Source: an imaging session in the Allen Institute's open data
# One picture, several sets of cells: a wandering eye and the upper layers of mouse visual cortex

A head-fixed mouse sees the same photograph flashed dozens of times, and a neuron in its visual cortex answers some flashes and ignores others. Such fickleness is often put down to noise or arousal. In this session, where the eye was pointing predicted the responses to the picture better than pupil size or running did. A shift of a few degrees silenced some cells and brought in others. The first flash after an eye movement also excited the population about as much as a real change of picture, although the pattern of activity still told the two apart.

The session holds two further lessons. The cells went on identifying the pictures through 38 minutes in which the mouse all but ignored its task. And many of the most dependable cells did their firing when the screen was blank.

## The circuit and the experiment

The recording follows 558 excitatory neurons in one plane of primary visual cortex, 175 micrometres deep, in layer 2/3. Cells in this layer combine input from layer 4 with local and long-range signals and pass the result to higher visual areas. Each is driven mainly by a small patch of retina, its receptive field. In this four-month-old female mouse they carried the slow calcium indicator GCaMP6s and were imaged 31 times a second. "Activity" below means calcium events inferred from fluorescence, which probably miss many single spikes.

For an hour, one of eight natural pictures flashed for a quarter of a second, with half a second of grey between flashes. The picture repeated until it changed, and licking after a change earned water. A few flashes were omitted. Five minutes of grey screen came before and after the task, followed by ten showings of a 30-second film. The pictures were not the set used in training, but the mouse had met them in eight earlier sessions, so they were no longer new.

Responses began about a tenth of a second after a picture appeared and were sparse, as is usual in this layer. The activity of 310 cells (56%) depended on which picture was showing, yet the median such cell was active on only 6% of presentations of its best picture. Just 38 cells supplied half of all activity. A relatively dependable core of 97 cells answered their best picture more than one time in ten, typically one in five, and 65 of these had no second picture that was even half as effective. Within this core, 56 cells peaked during the flash or just as it ended. I call them picture cells.

## Eye position decides which cells answer

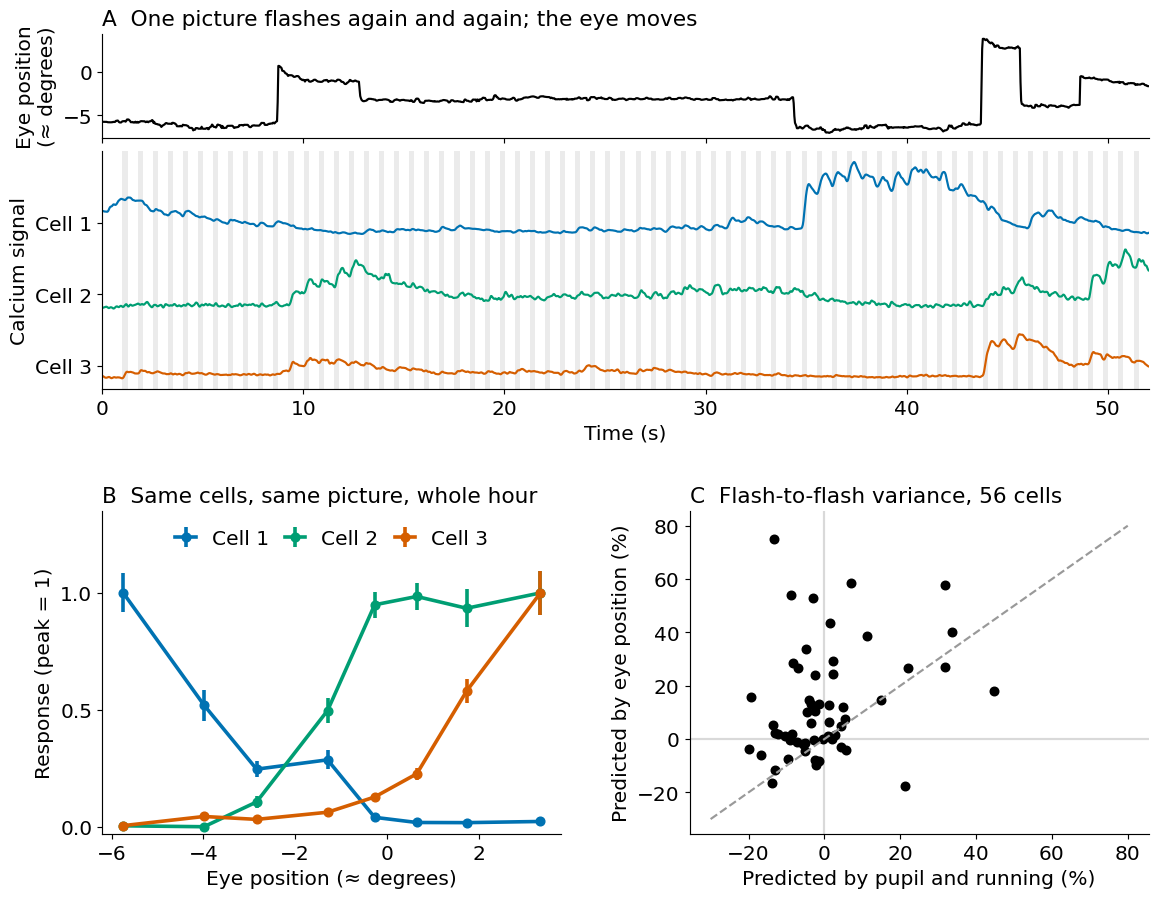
*A: three especially clear cells that prefer the same picture, during one run of its flashes (grey bars). B: their mean responses at different eye positions. C: response variance predicted in held-out data for each picture cell; negative values mean no predictive power.*

The eye moved mostly sideways. It made 159 quick jumps, or saccades, during the task, typically of about 5 degrees, and then held its new position for seconds. For 90% of the time it stayed within a span of about 11 degrees. These angles rest on an assumed eye geometry and may be underestimates.

Within that narrow span the picture cells changed their responses greatly. With eye position divided into a central zone and two side zones, the median cell gave only 15% as much response in its worst zone as in its best, measured on flashes not used to choose the zones. Cells disagreed about where the eye should be: 24 favoured one side, 18 the other and 14 the centre. The three cells in the figure represent the same picture over different, overlapping ranges of gaze.

The strength of the effect varied. Eye position predicted more than a quarter of the flash-to-flash variance in 14 picture cells, and 75% in the best. In the median cell it predicted only 6%, or 21% of the slower fluorescence signal, which pools several flashes. Pupil size and running together predicted nothing in the median cell and passed a quarter in only four.

Arousal is still a serious rival, because the eye tended to sit to one side when the pupil was wide (a correlation of 0.5). But 30 of the 56 cells depended on eye position after allowing for pupil, running, licking, brain movement and time in the session. Only 12 depended on pupil and running in the reverse comparison. Nor did the cells seem to slip out of focus, since their resting brightness differed by a median of only 1.4% between eye positions.

Saccades provide the sharpest test, because they move the eye in an instant while the picture stays the same. Across 103 such saccades, cells carried toward their favoured position raised their response from 0.6 to 2.8 times their average. Cells carried away fell from 2.2 to 0.8. The relationship was about as strong for the 61 saccades across which the pupil barely changed.

The probable mechanism is plain geometry. Receptive fields move with the eye, so a saccade slides an edge or texture into one cell's field and out of another's. The spike threshold could then turn a modest change of input into a nearly all-or-none change of output. If so, a cell's favoured eye position should depend on the picture, and it partly did. Among 69 cells that answered two pictures, the effect of eye position repeated well for the same picture (correlations of 0.66 to 0.79) and less well across pictures (0.31 to 0.39). That remainder leaves room for arousal, a true eye-position signal, or similar structure in the two pictures. Receptive fields were not mapped, so the geometric account is an inference.

## The population code moves with the eye

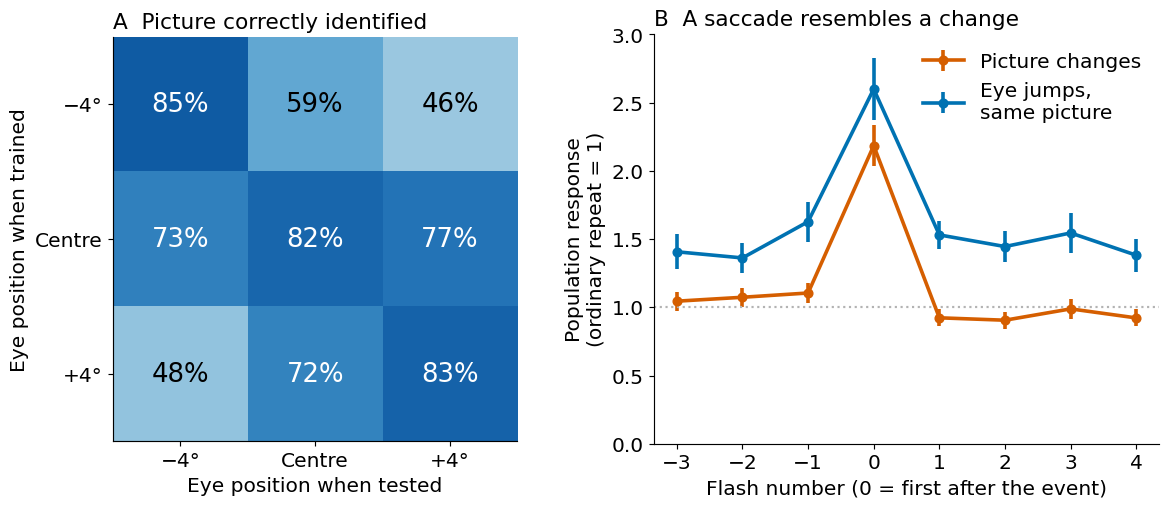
*A: how often a readout of all cells names the picture from one flash, when trained at one eye position and tested at another; chance is 12.5%. B: the mean response of all cells around picture changes and around saccades.*

Pooling hundreds of cells did not by itself remove the dependence on gaze. A linear readout trained and tested at the same eye position named the picture on 82 to 85% of flashes. Trained on one side and tested on the other, about 8 degrees away, it managed 46 to 48%. With the eye central, switching between wide and narrow pupils, or between early and late in the session, cost 3 percentage points at most. The code was thus far more stable against arousal and time than against a small turn of the eye.

The information was not lost, however. A readout trained across all eye positions reached 85%. A downstream neuron could gain tolerance to gaze by collecting input from several cells that prefer the same picture at different positions.

Eye position also shaped which cells fluctuated together. Across all pairs, responses to a repeated picture were only weakly correlated, at 0.03 on average. Picture cells that shared both a preferred picture and a favoured side had a correlation of 0.23 (60 pairs), rising to 0.36 among the more strongly gaze-dependent cells. Those with the same picture but opposite sides had −0.05 (54 pairs). Allowing for eye position brought the same-side value from 0.23 to 0.16 and the opposite-side value to 0.08. What looked like mild competition between groups was therefore explained by the eye. Most of the correlation within a group survived, and may reflect shared input or mutual connections. Cells preferring the same picture lay no closer together than chance.

## A saccade excites the cells as much as a change of picture

When the picture changed, the population responded 2.2 times as strongly as to an ordinary repeat, and on average 25 cells were active instead of 8. The excess was gone by the second flash. Cells outside the dependable core gained the most, threefold against 1.8-fold for picture cells. This is the standard change response, usually attributed to adaptation: repeated inputs weaken, and a new picture arrives through fresh ones.

If adaptation is tied to places on the retina, moving the eye should also bring fresh inputs into play. The cells behaved that way. On the first flash after a saccade, with the picture unchanged, the response rose from 1.4 to 2.6 times that of an ordinary repeat, and the number of active cells rose from 10 to 23. One flash later the response was back to 1.5. After allowing for pupil, running and eye position, a saccade multiplied the response by 1.8 and a real change by 1.7, a difference well within the uncertainty.

For a circuit that detects change by the amount of activity, this is a real ambiguity. A threshold on the number of active cells, set to pass 10% of repeats, passed 42% of real changes and also 42% of flashes after saccades. The pattern resolved it, because the cells still named the correct picture after 93% of saccades. A readout comparing the picture signalled on successive flashes passed 78% of changes but only 10% of flashes after saccades, the same as for ordinary repeats.

Two results warn against crediting adaptation alone. Larger saccades did not give clearly larger responses. And 22 saccades made on the plain grey screen also roughly doubled activity for the next second and a half. Other work has shown that a non-visual saccade signal reaches mouse visual cortex from the pulvinar, a nucleus of the thalamus (Miura and Scanziani, Nature, 2022). Such a signal, or the screen's edges moving on the retina, may contribute here. Whether saccades fooled the mouse is unresolved. Late in the session it licked after 2 of 14 eligible saccades, against 9% of other unchanged flashes, which is too few to judge.

## The cells report pictures that the mouse ignores

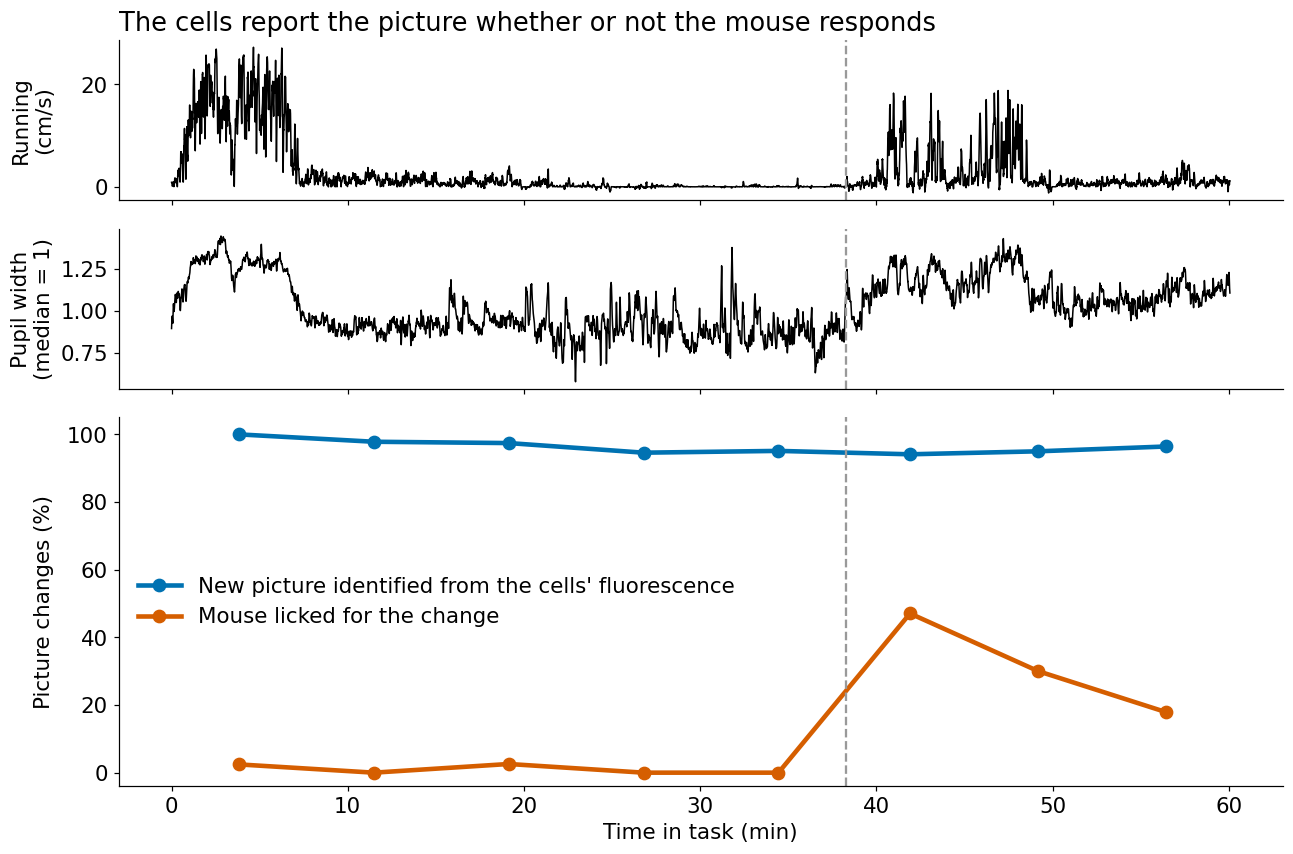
*Running, pupil width and performance over the hour. The dashed line marks when the mouse began to work.*

This mouse started late. In the first 38 minutes it responded to 2 of 204 changes. It then responded to 19 of 65, a poor rate but well above its 9% rate of licking to comparable unchanged flashes.

The cells' account of the picture did not follow this switch. The rise in their fluorescence identified the new picture on 97% of the ignored early changes and on 95% of the late ones. Inferred events gave 76% and 77%, erring mostly by naming the old picture, whose signal lingers. Even during half an hour of rest, fluorescence identified 96% of new pictures. The early failures therefore probably arose beyond this circuit, in motivation or in the decision to act.

The mean change response did grow, from 2.0 times the repeat response early to 2.8 times late. It is tempting to call this attention. But three very large responses supplied most of the growth, and without them the late value was 2.2. The mouse also moved its eyes more when working, and late hits and late misses evoked indistinguishable responses.

The population also surged briefly at times. On 27 occasions its activity climbed to between 4.5 and 11 times its median, usually as the pupil widened. Of these surges, 44% fell within two seconds of a saccade, against 15% expected by chance, so arousal and eye movement are entangled here. The largest came a few seconds before the rewarded change that began the working period. That is a single coincidence, but it suggests an abrupt rousing, perhaps driven by acetylcholine or noradrenaline.

## Many dependable cells fire between the pictures

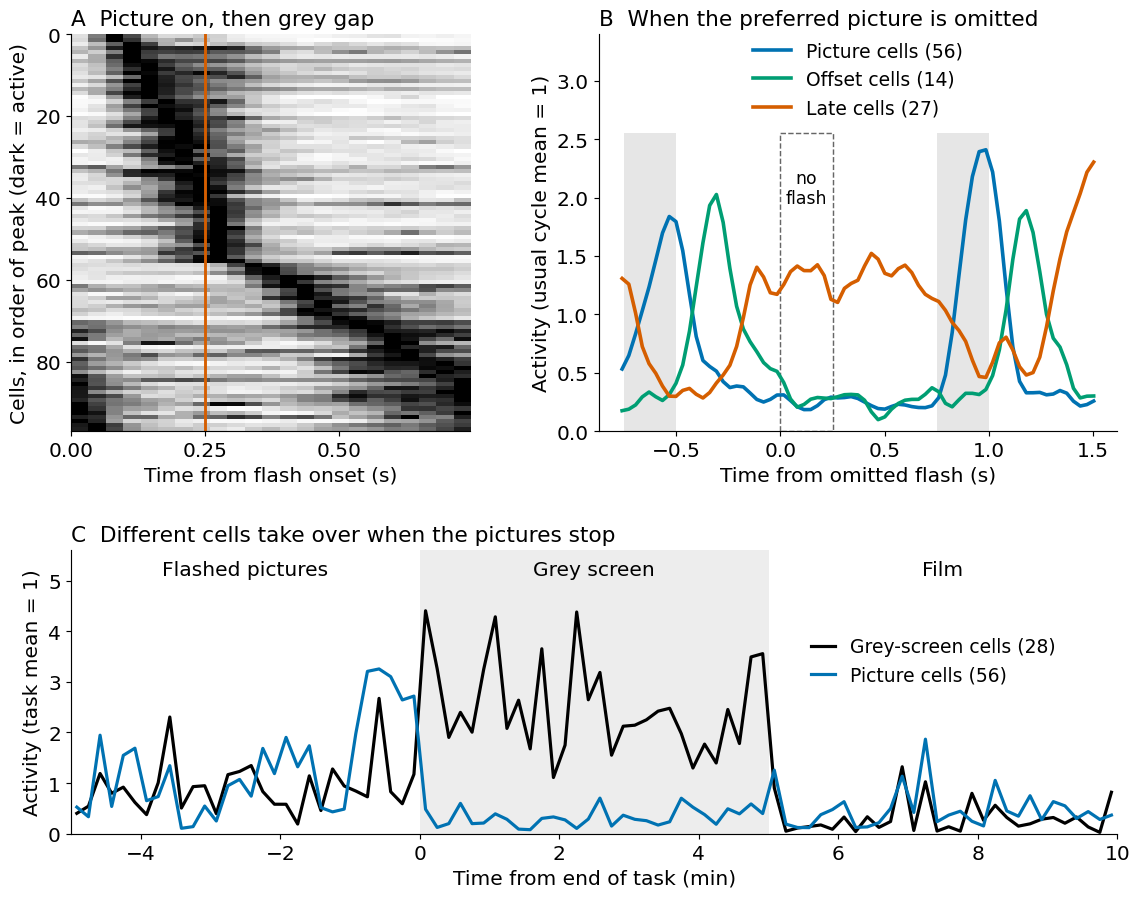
*A: timing of the 97 dependable cells for their preferred picture; the orange line marks the end of the flash. B: the three groups around an omitted flash; grey bars are real flashes. C: activity as the task gives way to grey screen and then film.*

Of the 97 dependable cells, 41 peaked in the grey gap. Their fluorescence rose during the gap, so this was not the indicator's slow decay. The division between flash and gap held for 90 of the 97 cells in separate halves of the data. Gap activity was specific to the picture just seen: in the last quarter second before the next flash, these 41 cells alone identified it 43% of the time, against 12.5% by chance.

Omitted flashes separated two kinds of gap cell. Fourteen offset cells peaked about 0.1 to 0.25 seconds after the picture vanished. When the flash was omitted, their activity dropped to a quarter. They needed a picture to end, as expected of cells driven by the reversal of local contrast or by rebound from inhibition.

The other 27, the late cells, rose toward the end of the gap and were cut off by the next flash. When that flash failed to come, the group kept firing until a picture returned, although about half its members faded and a few climbed further. The group was about twice as active in omissions that followed a cell's preferred picture as in other omissions. It showed no distinct burst at the moment the flash was due, and the population as a whole was no more active in an omission than in a normal cycle.

In this task, ramping between familiar pictures is known to be typical of VIP inhibitory neurons and rare in excitatory cells (Garrett and colleagues, eLife, 2020). The late cells are only 5% of this population, but they supplied about a fifth of its activity during the task. My guess is that each flash inhibits them, some pictures more than others, and that they rebound during the gap, helped by VIP neurons suppressing other inhibitory cells. This would produce an apparent anticipation without any prediction of the next flash.

## A blank screen favours its own cells

When the pictures stopped, the circuit did not fall quiet. Mean activity in the two grey periods was 0.96 and 1.24 times that in the task. What changed was which cells produced it.

The 28 cells most active in the opening grey period, 5% of the population, produced a quarter of all activity in the task and half in the closing grey period. Their summed activity rose within seconds of the last flash and averaged 2.5 times its task level, while the picture cells fell to a third of theirs. When the film began, the grey-screen cells dropped to 0.3 times their task level, with little change in pupil or running. The group was not uniform: 25 of the 28 were more active on grey than in the film, but only 17 were more active on grey than in the task.

Twelve of them were late cells. Likewise, the 57 cells that were significantly more active during omissions were typically twice as active on the long grey screens as in the task, whereas other cells were about two-thirds as active. In such cells, late firing, omission firing and "spontaneous" activity may be one phenomenon: patterned input holds them down and a uniform screen releases them. The film, which has no gaps, would suppress them most. This fits only about half of the late cells, however. The other 14 were less active on prolonged grey than in the task, and may need a recent picture to fire.

## Few cells answer to nothing

The film drove repeatable responses in 194 cells (35%). Being selective for the still pictures said almost nothing about this: 36% of picture-selective cells followed the film, as did 33% of the rest.

Only 72 cells (13%) showed no relation to picture identity, flash timing, omissions or the film. They were quiet, with a median of 73 events in the session against 180 for other cells, but 69 of them produced at least one large calcium transient. The count depends on the measure, since fluorescence reveals weak picture dependence in many more cells, some of it probably borrowed from surrounding tissue. Given that a few degrees of gaze could switch a dependable cell off, it is a reasonable guess that many silent cells never had the right feature fall on their receptive field.

All of this comes from one plane in one mouse, on a day when it worked little and its eye was free to wander. It shows that in such a session, a fixed picture on the screen is not a fixed stimulus for the cortex.

